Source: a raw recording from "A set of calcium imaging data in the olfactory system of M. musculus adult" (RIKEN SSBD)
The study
In vivo two-photon GCaMP imaging of sensory neuron cell bodies, their axon terminals in olfactory bulb glomeruli, and mitral/tufted cell dendrites and cell bodies. The collection was made to compare activity during nasal airflow (natural breathing, artificial sniffing or continuous flow) and during odors at several dilutions.

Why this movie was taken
It is trial 4 at airflow rate 300 (probably mL/min) in field posterior3, one of repeated trials at rates 100, 200 and 300. It films mitral/tufted cell dendrites in glomeruli of a living adult mouse; the GCaMP variant is not recorded. Both panels show the same 509 x 509 µm field, 1.99 µm per pixel. Left: gray fluorescence, fixed contrast, lightly smoothed. Right: dF/F against the mean of 0-9 s, blurred by 4 µm: black no change, red +30%, yellow +80%, white +150% or more, blue -25%, cyan -50%. There are 104 frames, 0.429 s apart, covering 0.0-44.2 s of a 45 s recording, with a 3-frame running mean. Stimulus times are not recorded: onset at about 13 s is only inferred from sampled trials of the series, and the end is unknown. Motion, bleaching and detector offset are uncorrected. Sniffs cannot be resolved; fast flicker or banding may be aliasing.

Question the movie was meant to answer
Does fluorescence in the mitral/tufted cell dendrites change during nasal airflow at this rate and, if so, where, when and in which direction?

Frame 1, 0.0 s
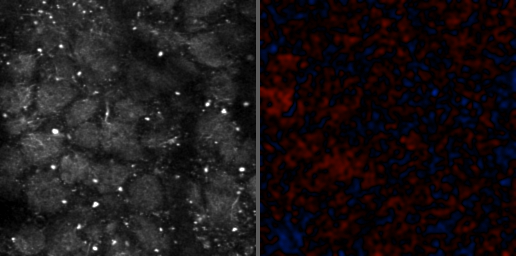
Each rounded patch of neuropil here is an olfactory glomerulus, roughly 55-85 µm across, where mitral and tufted cells spread their apical dendritic tufts. In the mouse, sensory axons expressing the same odorant receptor converge on a glomerulus and release glutamate onto these tufts, while periglomerular and other local interneurons shape the response through inhibition. Calcium entering the dendrites through glutamate receptors and voltage-gated channels brightens GCaMP, so fluorescence reports postsynaptic excitation slowly and indirectly. Because many olfactory sensory neurons also respond to mechanical force, airflow without added odor can drive this circuit; the trial asks which glomeruli are excited or suppressed at rate 300.

At this moment the dendrites appear to be at rest. The glomeruli carry dim, fairly even GCaMP signal, separated by darker gaps that probably hold juxtaglomerular cell bodies and vessels. A few thin processes look like dendrite segments; the scattered intense puncta cannot be identified from this frame and need not be active. Against the 0-9 s mean, most of the field shows only fine-grained noise, but a few glomeruli sit slightly above it, by only about 5-10%. This may be spontaneous or breathing-related activity, or early bleaching or drift; it lies inside the baseline window, well before the inferred onset, so it is not evidence of an airflow response.

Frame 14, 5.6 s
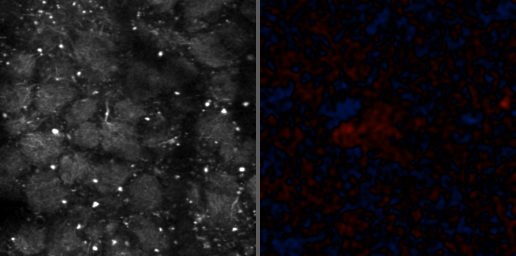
The mitral/tufted dendrites are spontaneously active before the inferred airflow onset, with individual glomeruli rising and falling on their own schedules. One glomerulus dips about 5% below baseline near 1.7 s, brightens across its whole tuft by roughly 10% at 4.3-4.7 s, and is back near baseline by 5.6 s. A corner glomerulus pulses by about 9% at the same time. Another is up about 7% at 2.1 s, then sits about 7% below its mean from 4.3 to 5.6 s, just as two adjoining glomeruli become mildly elevated, by 4-7%.

Because these changes fill single glomeruli and reverse within a second or two, they fit shared calcium activity better than bleaching or whole-field drift, which weakens those explanations for the patchy signal noted earlier. In other work, external tufted cells burst intrinsically, and gap junctions and glutamate spillover synchronize cells within a glomerulus; something similar probably operates here. Breathing-driven input, aliased by slow sampling, could also contribute. The neighbors' opposite signs might reflect inhibition, but independent timing suffices. An airflow response must exceed this background of about 10%.

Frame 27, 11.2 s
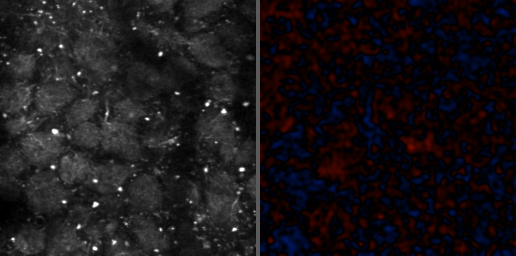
The mitral/tufted tufts are still in their resting regime: glomeruli keep fluctuating one at a time, and nothing yet resembles a common response to airflow. The adjoining pair that was elevated at 5.6 s fades by 7.3 s. The tuft that burst at 4.3-4.7 s now falls about 8% below its mean by 6.4 s and recovers slowly, still about 4% low at 8.6 s. The corner glomerulus swings more widely: it is about 9% low at 7.7 s, rises about 14% across its tuft at 9.4 s, and is about 6% low again by 11.2 s, when a different glomerulus is mildly raised.

That sequence offers a simpler reading of the dips than inhibition. If a tuft fires intermittent bursts, its average sits above its quiet level, so the pauses appear negative. Periglomerular inhibition could still shape those pauses, but this movie cannot separate the two. The lack of a lasting shift across the field also argues against strong bleaching so far.

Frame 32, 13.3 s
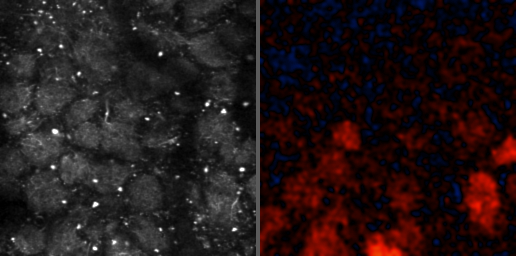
Many mitral/tufted tufts are now excited together, the first event in this trial that looks like a shared external drive. Until 12.9 s the tufts kept to their resting regime: one glomerulus stayed about 6% low around 12.0-12.4 s, and another rose about 6% by itself. At 13.3 s, within one sampled step, several glomeruli in one half of the field brighten by roughly 15-30%, with weaker rises in their neighbors. The other half barely changes, and one patch there is slightly low.

The timing matches the inferred airflow onset, so sensory axons probably began releasing glutamate onto these tufts at once. The same step falls at 13.3 s in the five companion trials of this field that were checked, at rates 100 to 300, so the drive is tied to the trial clock and a chance breath is unlikely. The signal fills whole glomeruli while landmarks stay put, which argues against motion. Unequal amplitudes could reflect receptor-dependent mechanosensitivity, reported in other work, or differing local inhibition; trace odorants remain possible. Frame averaging blurs the true onset and rise speed, and whether the response lasts is not yet known.

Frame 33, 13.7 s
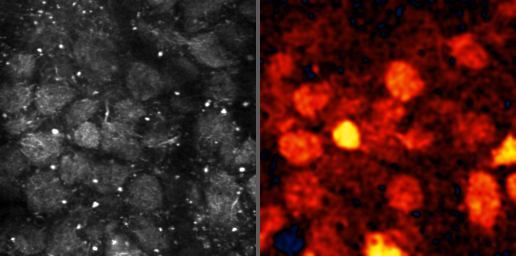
The mitral/tufted response has spread across the field and strengthened, with individual tufts driven very unequally. One small glomerulus climbs from roughly 15% to about 90% above baseline in one step, and its dendrites are now plainly brighter in raw fluorescence than the tissue around them. Two at the edges of the field reach about 70-75%, while many others, including several silent at 13.3 s, rise about 20-40%. Recruitment of the formerly quiet half means its earlier silence was not insensitivity; a scan line reaching that half before airflow began could have produced the split.

One glomerulus moves the other way: the corner one, which had been slightly raised, falls to about 5% below its mean as everything around it brightens. Inhibition recruited by active glomeruli, through periglomerular or short-axon cells, could lower calcium there. The step is no larger than its resting dips, but the same glomerulus falls at this moment in the companion trials too, which makes a coincident pause in spontaneous bursting unlikely. Its neighbor, among the first to brighten, is still raised by 15-20%.

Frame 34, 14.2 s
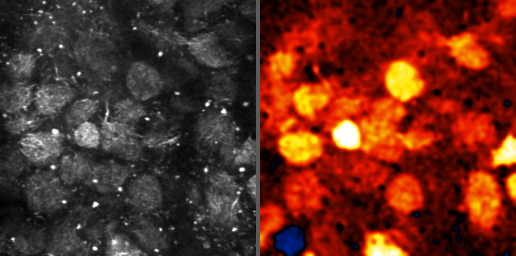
Airflow-linked excitation of the mitral/tufted tufts is still building, and the ranking among glomeruli is sharpening. The small leading glomerulus jumps from about 90% to at least 150% above baseline, where the scale saturates. Several tufts near 25-40% at 13.7 s now reach roughly 50-90%, while others gain little. The three-frame averaging can stretch an abrupt rise into a ramp this long, so the climb need not mean slow recruitment. Sustained glutamate release, dendritic spiking and GCaMP's own lag could all add to it.

The ground between glomeruli also rises, by about 15%, probably from out-of-focus dendrites and scattered light.

The opposing glomerulus has deepened to about 13% below its mean, uniformly across its tuft and below any dip it made at rest, while its surroundings brighten. That makes active suppression more likely than a chance pause, perhaps by interglomerular inhibition silencing ongoing bursts, though reduced sensory input could look the same. A gradual fall is also what GCaMP would show as calcium clears from tufts that stopped bursting abruptly.

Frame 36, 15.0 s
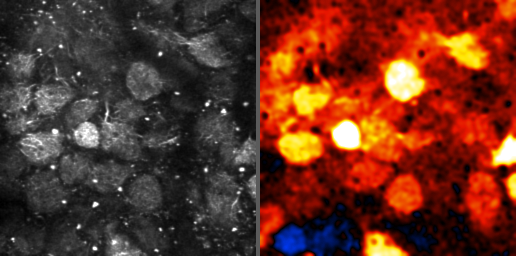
Excitation of most mitral/tufted tufts crests at 14.6 s, and by 15.0 s they diverge: some keep gaining calcium while others already lose it, so the airflow-linked response is no longer a common rise. The small leader stays saturated, a larger round glomerulus climbs from roughly 90% to about 135%, and one at the field's edge reaches saturation. Two elsewhere fall, from about 30% to 15% and from about 50% to 30%. Persistent sensory input probably sustains the first group, while receptor adaptation, presynaptic inhibition of sensory terminals or local inhibition of the tufts could curtail the second.

The suppressed glomerulus deepens to about 21% below its mean. The decrease also takes in its neighbor, which was excited by 15-20% at 13.3-14.2 s and now sits about 9% low. This brief excitation followed by loss repeats in the companion trials, so a focus shift is a poor explanation, as is a chance lull. The lag of about a second behind the excitation fits recruited interglomerular inhibition, or ongoing bursts stopping after a brief drive.

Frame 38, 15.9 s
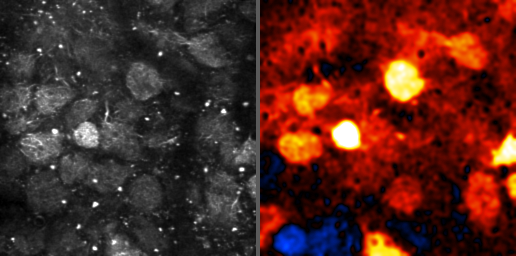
Most mitral/tufted tufts are now losing calcium, so the airflow-linked response is shrinking from broad excitation to a few strongly driven glomeruli. A tuft near the field's edge drops fastest, from about 70% to 20% above baseline, and the tuft beside the small leader falls from nearly 60% to 30%, both mostly by 15.4 s. Three others slide more steadily from about 75-85% to 45-60%, and a weaker round one from about 40% to 25%. The large round glomerulus slips only slightly, to just under 120%, while an oval one holds around 30%. The leader stays saturated on the scale, but its raw fluorescence has already begun to slip.

These unequal rates argue against simple bleaching or all tufts losing input together. Receptor adaptation, presynaptic inhibition or local feedback inhibition probably curtails some tufts sooner, though a changed breath could contribute.

The suppressed glomerulus stays about 22% low and its neighbor about 12% low, making a brief bursting pause less likely. A second patch, at the opposite flank of a still-excited glomerulus, begins to sink by about 5%, perhaps from inhibition outlasting weak excitation.

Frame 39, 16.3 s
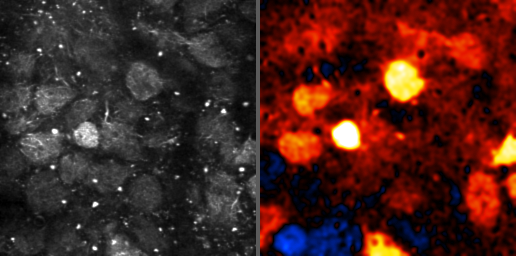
The mitral/tufted response keeps contracting: weakly driven tufts return toward rest while the strongest hold most of their calcium. The weaker round glomerulus falls from about 23% to 14% above baseline, and the one near the dendrite bundle from about 45% to 30%. The two glomeruli nearest the small leader slip from roughly 60% to 50%. The large round glomerulus loses little, staying above 100%, an oval one near the edge holds around 30%, and the leader remains saturated. The brightest edge tuft drops more, from about 140% to just under 120%, so strong drive alone does not protect a tuft from losing calcium.

If GCaMP clears at similar rates in all tufts, the fast decliners show how quickly calcium can drop, so the slow ones are probably still being driven. Differences in calcium buffering or indicator saturation could also contribute. The tissue between glomeruli dims too, as expected if it reflects out-of-focus dendrites.

The suppressed glomerulus and its neighbor stay equally low. Their suppression therefore does not track the fading broad excitation; the remaining strong glomeruli, slow GABA-B signaling or continued loss of bursting could sustain it.

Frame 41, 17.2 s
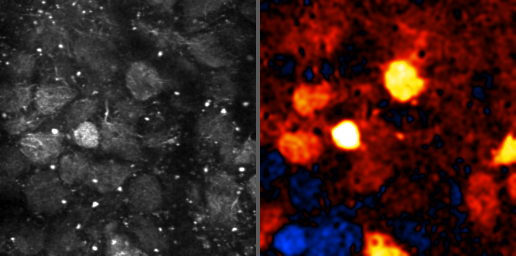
The mitral/tufted tufts are separating into a small sustained group and a larger group back at, or slightly below, rest. The glomerulus at the end of the dendrite bundle loses its drive fastest, falling from about 32% to 19% above baseline by 16.7 s and nearly merging with its surroundings by 17.2 s. The weaker round glomerulus also approaches baseline. The two tufts nearest the leader slip only slightly, while the large round one stays near 100% and the leader remains saturated, so continued sensory input probably still supports them.

Suppression gains only a little ground: a round glomerulus near the corner that was excited at first is now about 5% below its mean across its tuft. This late, glomerulus-shaped dip fits inhibition unmasked as excitation fades, or a halt in spontaneous bursting. It is no deeper than dips the tufts made before airflow, so it is weak evidence on its own. Its clear border and the steady bright tufts make a focus shift unlikely.

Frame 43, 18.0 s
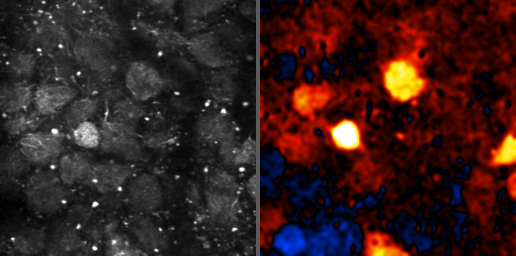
The mitral/tufted tufts that had been holding at a middling level are now dropping out one by one. The two glomeruli nearest the small leader had declined together, but they part here. One eases from about 45% to 38% above baseline by 17.6 s, then falls to roughly 22% by 18.0 s, while the other stays near 42-45%. Frame averaging softens such a step, so its tuft probably lost drive abruptly, through reduced glutamate release or local inhibition; shared bleaching or focus drift would not spare its neighbor. An oval tuft near the field's edge slides more evenly, from about 22% to 10%.

The leader remains saturated, the bright edge tuft holds near 90% and the large round glomerulus slips from near 100% to about 87%, so airflow or its sensory input has probably not simply ended.

The strongly suppressed glomerulus and its neighbor stay low. The round one that dipped at 17.2 s is unchanged at about 5% below its mean, so its small decrease is at least not a momentary lull.

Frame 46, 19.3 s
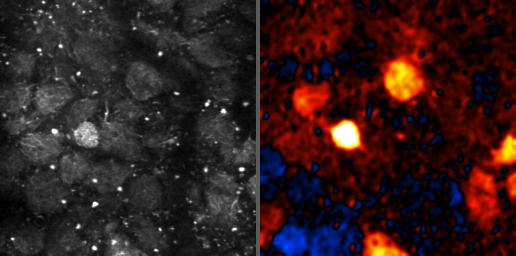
An oval mitral/tufted tuft near the field's edge is re-excited while most others keep losing calcium. Its glomerulus, which had slid to about 10% above baseline by 18.0 s, barely changes at 18.4 s, then climbs to roughly 22% by 19.3 s. The rise fills the tuft and stops at its border, while the adjoining low strip stays low, so drift does not explain it. The same tuft rises at this moment in the other trials checked at rates 200 and 300, so a chance intrinsic burst is unlikely: it is tied to the stimulus. A rhythmic airflow input too fast for this scan would fit, because each tuft would be sampled at its own phase of the rhythm. Its earlier decline was therefore not simply fading airflow drive.

The strong group is weakening too: the large round glomerulus slips from about 87% to 67%, and the brightest edge tuft from the low 90s to 77%, consistent with slow adaptation or feedback inhibition, perhaps with the same rhythm superimposed. The leader stays saturated. Much of the neuropil between these tufts sinks to, or slightly below, its mean, and the suppressed glomerulus and its neighbor remain low.

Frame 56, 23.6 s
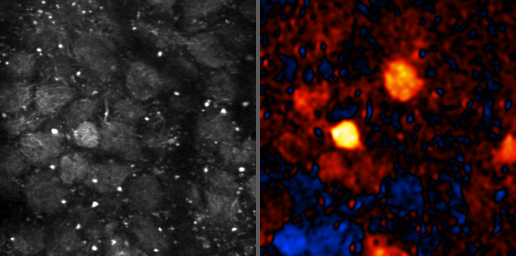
The strongest mitral/tufted tufts keep losing calcium, with a slow-looking rhythm riding on the decline. The small leader leaves saturation by 22.3 s and reaches roughly 115% above baseline by 23.6 s; the large round glomerulus slips from about 67% to 54%, and the bright edge tuft from about 77% to 40%. The overall decline up to 23 s fits adaptation or presynaptic inhibition better than an abrupt airflow stop.

The re-excited oval tuft fades to about 8% at 21.0 s, returns to 22% at 22.7 s, then falls again. A bright tuft at the field's border rises and falls in step with it, while the large round glomerulus and a tuft near the leader swing the opposite way. The phase shifts steadily across the field in the scanning direction, and the same swings recur in companion trials. That pattern is expected if inhalation-like drive near 2 Hz is sampled too slowly, so these tufts are probably following a shared rhythm rather than bursting independently.

Two adjoining glomeruli beside the leader rise to about 12-20% by 23.6 s, as another round one dips about 8%. A low patch at the opposite edge recovers almost to baseline, but the strongly suppressed glomerulus stays about 21% below its mean, so its suppression outlasts most of the excitation.

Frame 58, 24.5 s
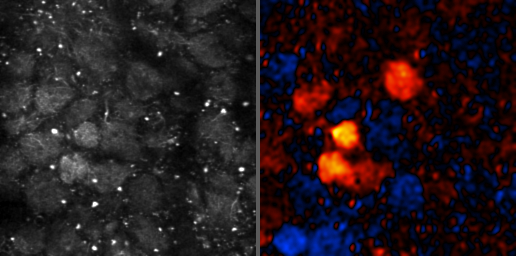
The airflow-excited mitral/tufted tufts now lose calcium faster and together, while a tuft beside the leader gains it. Within 0.9 s the small leader falls from about 115% to 63% above baseline and the large round glomerulus from 54% to 33%. Two tufts at the field's edges drop from roughly 30-40% to 5-10%. Because drive fails in widely separated glomeruli at once, and does so at this same time in the companion trials at rates 200 and 300, airflow has very probably ended, about 10 s after it began.

One of the rising pair climbs from about 20% to 54%, brightening in raw fluorescence too, and its neighbor reaches about 16%. The main rise coincides with the strong tufts' collapse, exceeds the baseline bursts seen earlier and recurs in every companion trial checked. In one of those, at rate 100, the strong tufts had largely faded seconds before, yet this tuft still rose at the same time. That favors an offset response to airflow ending over release from the strong neighbors' inhibition; in other work, some juxtaglomerular neurons respond to odor offset [PMC3578271]. Neuropil beside the leader sinks about 5-10% below its mean, and the strongly suppressed glomerulus has barely begun to change.

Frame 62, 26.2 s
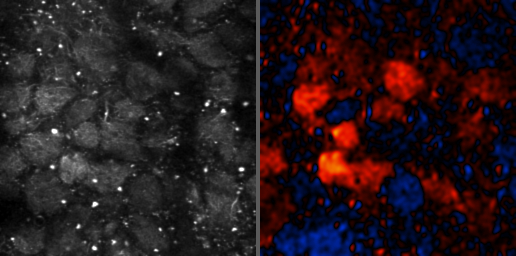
The mitral/tufted network is losing its airflow-linked excitation while a second, weaker set of tufts is recruited. The small leader keeps losing calcium smoothly, from about 63% to 30% above baseline, as if its drive has mostly gone and calcium and GCaMP are clearing. The large round glomerulus eases only from 33% to 24%, so residual input or slower calcium clearance may support it.

Meanwhile weaker tufts regain calcium: one on the leader's opposite side from the rising pair strengthens from about 20% to 30%, and scattered glomeruli near rest rise to 12-20%, including the edge patch that had been low during airflow. That patch rises after airflow in the companion trials as well, so an offset response or rebound from suppression fits it better than chance bursting. Within the pair, the brighter tuft peaks at about 57% near 24.9 s and then eases, while its neighbor holds around 20%.

The strongly suppressed glomerulus finally begins recovering, from about -19% to -9%, and low neuropil beside the leader moves back toward its mean. This fits waning inhibition and returning bursts after airflow ended, though other glomeruli remain low and an edge tuft that had been strongly excited sinks about 8%.

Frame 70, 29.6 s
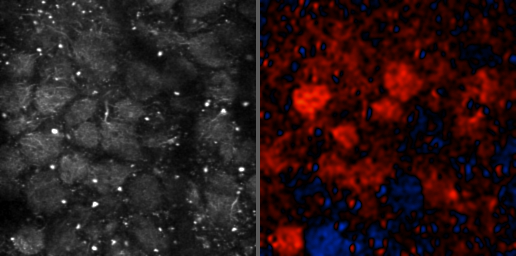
The suppressed mitral/tufted tuft not only recovers but overshoots: the corner glomerulus passes its mean near 27.3 s, reaches about 17% above it by 28.3 s and 22% by 29.6 s. Its immediate neighbor, suppressed with it, stays about 12% low, so local control of each tuft persists. The corner tuft recovers and rises at about this time in the companion trials too, which fits rebound excitation after a long inhibition, or strong bursting resumed as inhibition lifts. In other work, short-axon cells inhibit external tufted cells with GABA while their dopamine boosts the rebound that follows [PMC7304284].

The late-rising pair now loses its drive. Its brighter tuft falls from about 43% above baseline to 32-34% around 27.5-28.3 s, then drops to roughly 15% by 29.6 s. Its neighbor holds near 20-24% until 28.8 s, then sinks with it. The shared late fall suggests common input or inhibition.

The leader slows near 20%, while the large round glomerulus stays around 20% and the tuft on the leader's other side around 25-30%. Calcium clearance alone should keep lowering them, so ongoing activity or residual input probably sustains them. The small low glomerulus beside the leader returns to its mean by 27.0 s, consistent with waning inhibition.

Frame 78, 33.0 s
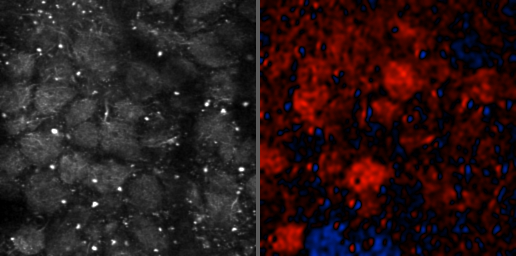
The mitral/tufted tufts now run mostly on their own schedules, with almost nothing left of the airflow-linked excitation. The small leader loses its last excess calcium, from about 19% above baseline to 6% by 30.9 s and its mean by 31.7 s, and stays there. Its slow late phase was therefore probably fading residual activity. The tuft on its other side eases from about 30% to 20%. The large round glomerulus stays near 15-20%, so ongoing bursting or breathing-driven input probably still supports it.

The weaker member of the late-rising pair brightens again, from about 11% to 23% by 32.6 s, while its brighter partner stays near 11%. The two tufts are therefore not locked together, and this second rise favors intermittent bursting in that tuft.

The corner glomerulus pulses, dipping to about 12% at 30.9 s and climbing to 34% at 32.2 s, more than twice its largest resting pulse in this trial, beside its persistently low neighbor. Its bursting is thus stronger after airflow than before it. A round low glomerulus recovers from about -7% to its mean by 32.6 s, while a border tuft that had been strongly excited sinks to about 12% below its mean from 31.3 s, so recovery is local rather than field-wide.

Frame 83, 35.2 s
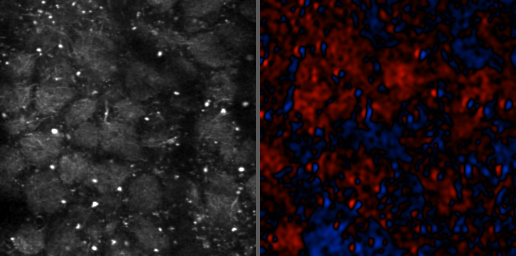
The mitral/tufted tufts stay in their independent regime, and most of the elevated ones lose calcium, each at its own time. The re-brightened member of the late-rising pair drops first, from about 24% above baseline to 11% by 33.9 s. That brief peak and fast fall fit a short burst rather than returning airflow drive. Meanwhile, the large round glomerulus strengthens slightly to about 23%, and the small glomerulus beside it to about 21%. Both then fade together from 34.3 s, to roughly 13% and 9%, perhaps through shared input or coincident bursting.

The broad glomerulus beside the leader slips from near its mean to about 5% below by 34.7 s and stays there, a change no larger than those seen at rest. Local inhibition or a pause in bursting could explain it. The corner tuft dips from 20% to 11% and only slightly rebounds beside its persistently low neighbor, so activity remains local. Much of the field dims a little by 35.2 s, but only because it loses a small elevation left after airflow and returns toward its starting mean, so bleaching need not be invoked.

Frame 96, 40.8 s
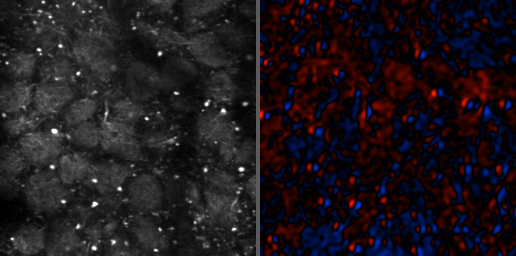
The mitral/tufted tufts stay in their independent regime, with brief bouts of activity over a generally quieter field and no sign of a second airflow response. The corner glomerulus shows this best: its tuft falls to about 5% above its mean by 36.0 s, climbs to nearly 30% by 37.8 s, drops to 11%, partly rebounds, and is almost at its mean by 40.8 s. Its neighbor stays about 10% low until the end, when it becomes slightly shallower. Repeated pulses confined to one tuft fit intermittent bursting, although aliased breathing input could contribute.

The broad glomerulus that had dipped returns near its mean by 36.5-36.9 s, so its low state was probably a passing lull or transient inhibition. Two other tufts, raised about 10-15% at 36.9 s, fade by 39.9 s. A tuft at the end of the dendrite bundle rises from about 6% below its mean to 7% above it at 37.8 s, then dips again. By 40.8 s the field sits close to its starting mean, so there is little sign of slow bleaching; opposite-signed edges on the puncta betray a slow sideways drift of about a micrometer, too small to create whole-glomerulus changes.

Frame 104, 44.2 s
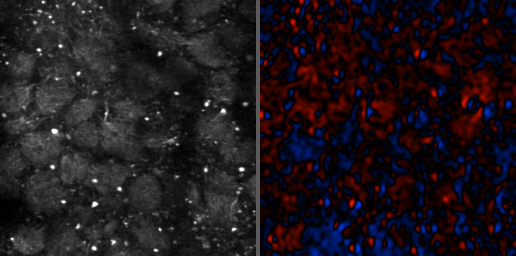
The mitral/tufted tufts end the trial with independent, short bouts, close in size to those before airflow. The oval glomerulus beside the upright dendrite segment rises from near its mean to about 10% above it by 41.6-42.5 s, then is almost back by 42.9 s. The tuft across that dendrite peaks earlier, at about 13% near 41.2 s, while the broad glomerulus below them dips about 5% and recovers by 44.2 s. The rise fills the oval tuft, so the slight movement at the dendrite's edges cannot explain it; an intrinsic burst or brief breathing input could.

The corner tuft pulses again to about 14%, and its neighbor is back to about 10% low, so the shallowing at 40.8 s was not lasting recovery.

Over the trial, tufts were mostly excited from about 13 s, a few were suppressed, and the pattern largely collapsed at 23.6-24.5 s, followed by late-rising tufts and the corner tuft's rebound. The same sequence recurs in the companion trials of this field, which ties it to the stimulus rather than to chance; recorded valve times would still be needed to fix the airflow period.

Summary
In each glomerulus, sensory axons release glutamate onto mitral and tufted dendrites, while local interneurons limit the response; GCaMP reports the resulting dendritic calcium. Until 12.9 s single tufts fluctuated independently by about 5-15%, probably through intrinsic bursting. At 13.3-13.7 s many tufts gained calcium almost together, as expected if airflow drove sensory axons through mechanosensitivity. Most peaked at 14.6 s, with a small leading glomerulus above +150%, while one corner glomerulus sank to about 22% below its mean by 15-16 s. Weak tufts lost calcium within seconds, but a few strong ones stayed bright past 18 s, so adaptation or inhibition probably acted unequally. From about 17 to 23 s several tufts waxed and waned in a pattern suggesting a rhythm near 2 Hz, sampled too slowly. The strong tufts collapsed together at 23.6-24.5 s, very probably because airflow ended, while one glomerulus rose to 57% and its neighbor to about 20%. The corner tuft then recovered, overshooting to 34% at 32.2 s. The leader was back near its mean by 31.7 s, and short bouts continued to 44.2 s.

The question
Largely answered. Dendritic fluorescence rises in most glomeruli, unequally (13.3-15.0 s; see 14.6 s), and falls in the corner glomerulus from 13.7 s and in its neighbor from about 15.0 s, after a brief rise. Only a few tufts remain strongly excited at 18.0 s, and most of that excitation is gone by 24-31 s. The shared onset, glomerulus-shaped borders, raw brightening and opposite signs argue against motion or bleaching: drift stays near a micrometer and the field returns to its starting mean. Three more trials at rate 300, one at 200 and one at 100 repeat the onset, corner suppression and late rise at the same times, so the pattern is stimulus-locked. In the single rate-100 trial checked, the strong tufts faded much sooner; one trial cannot establish rate dependence. Stimulus times and breathing are not recorded, and trace odor is not excluded.

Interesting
1. The suppressed glomerulus is the corner one that pulsed at 9.4 s. It fell well below its resting troughs during airflow, began recovering only after about 24.5 s and then pulsed more strongly than before. Airflow may silence ongoing bursting through interglomerular inhibition or reduced sensory input, with rebound afterward. Suppression and rebound: confident, as they recur in the other trials; mechanism: unsure. Test by imaging sensory terminals alongside tufts, with GABA receptors blocked locally.

2. One weakly excited glomerulus rose to 57% just as the strong tufts collapsed. In the rate-100 trial it rose at the same time although the strong tufts had largely faded earlier, so an offset response is likelier than release from their inhibition. Fairly confident. Test by varying airflow duration with recorded valve times.

3. The large round glomerulus is nearly invisible at rest, plain at 14.2 s and dark again at 44.2 s. Its tuft may have little resting calcium activity, or sparse or deep labeling. The change is clear; its cause is not, and a dim baseline makes its dF/F sensitive to the uncorrected detector offset. Test with offset-corrected imaging, a calcium-independent label and focal stacks.

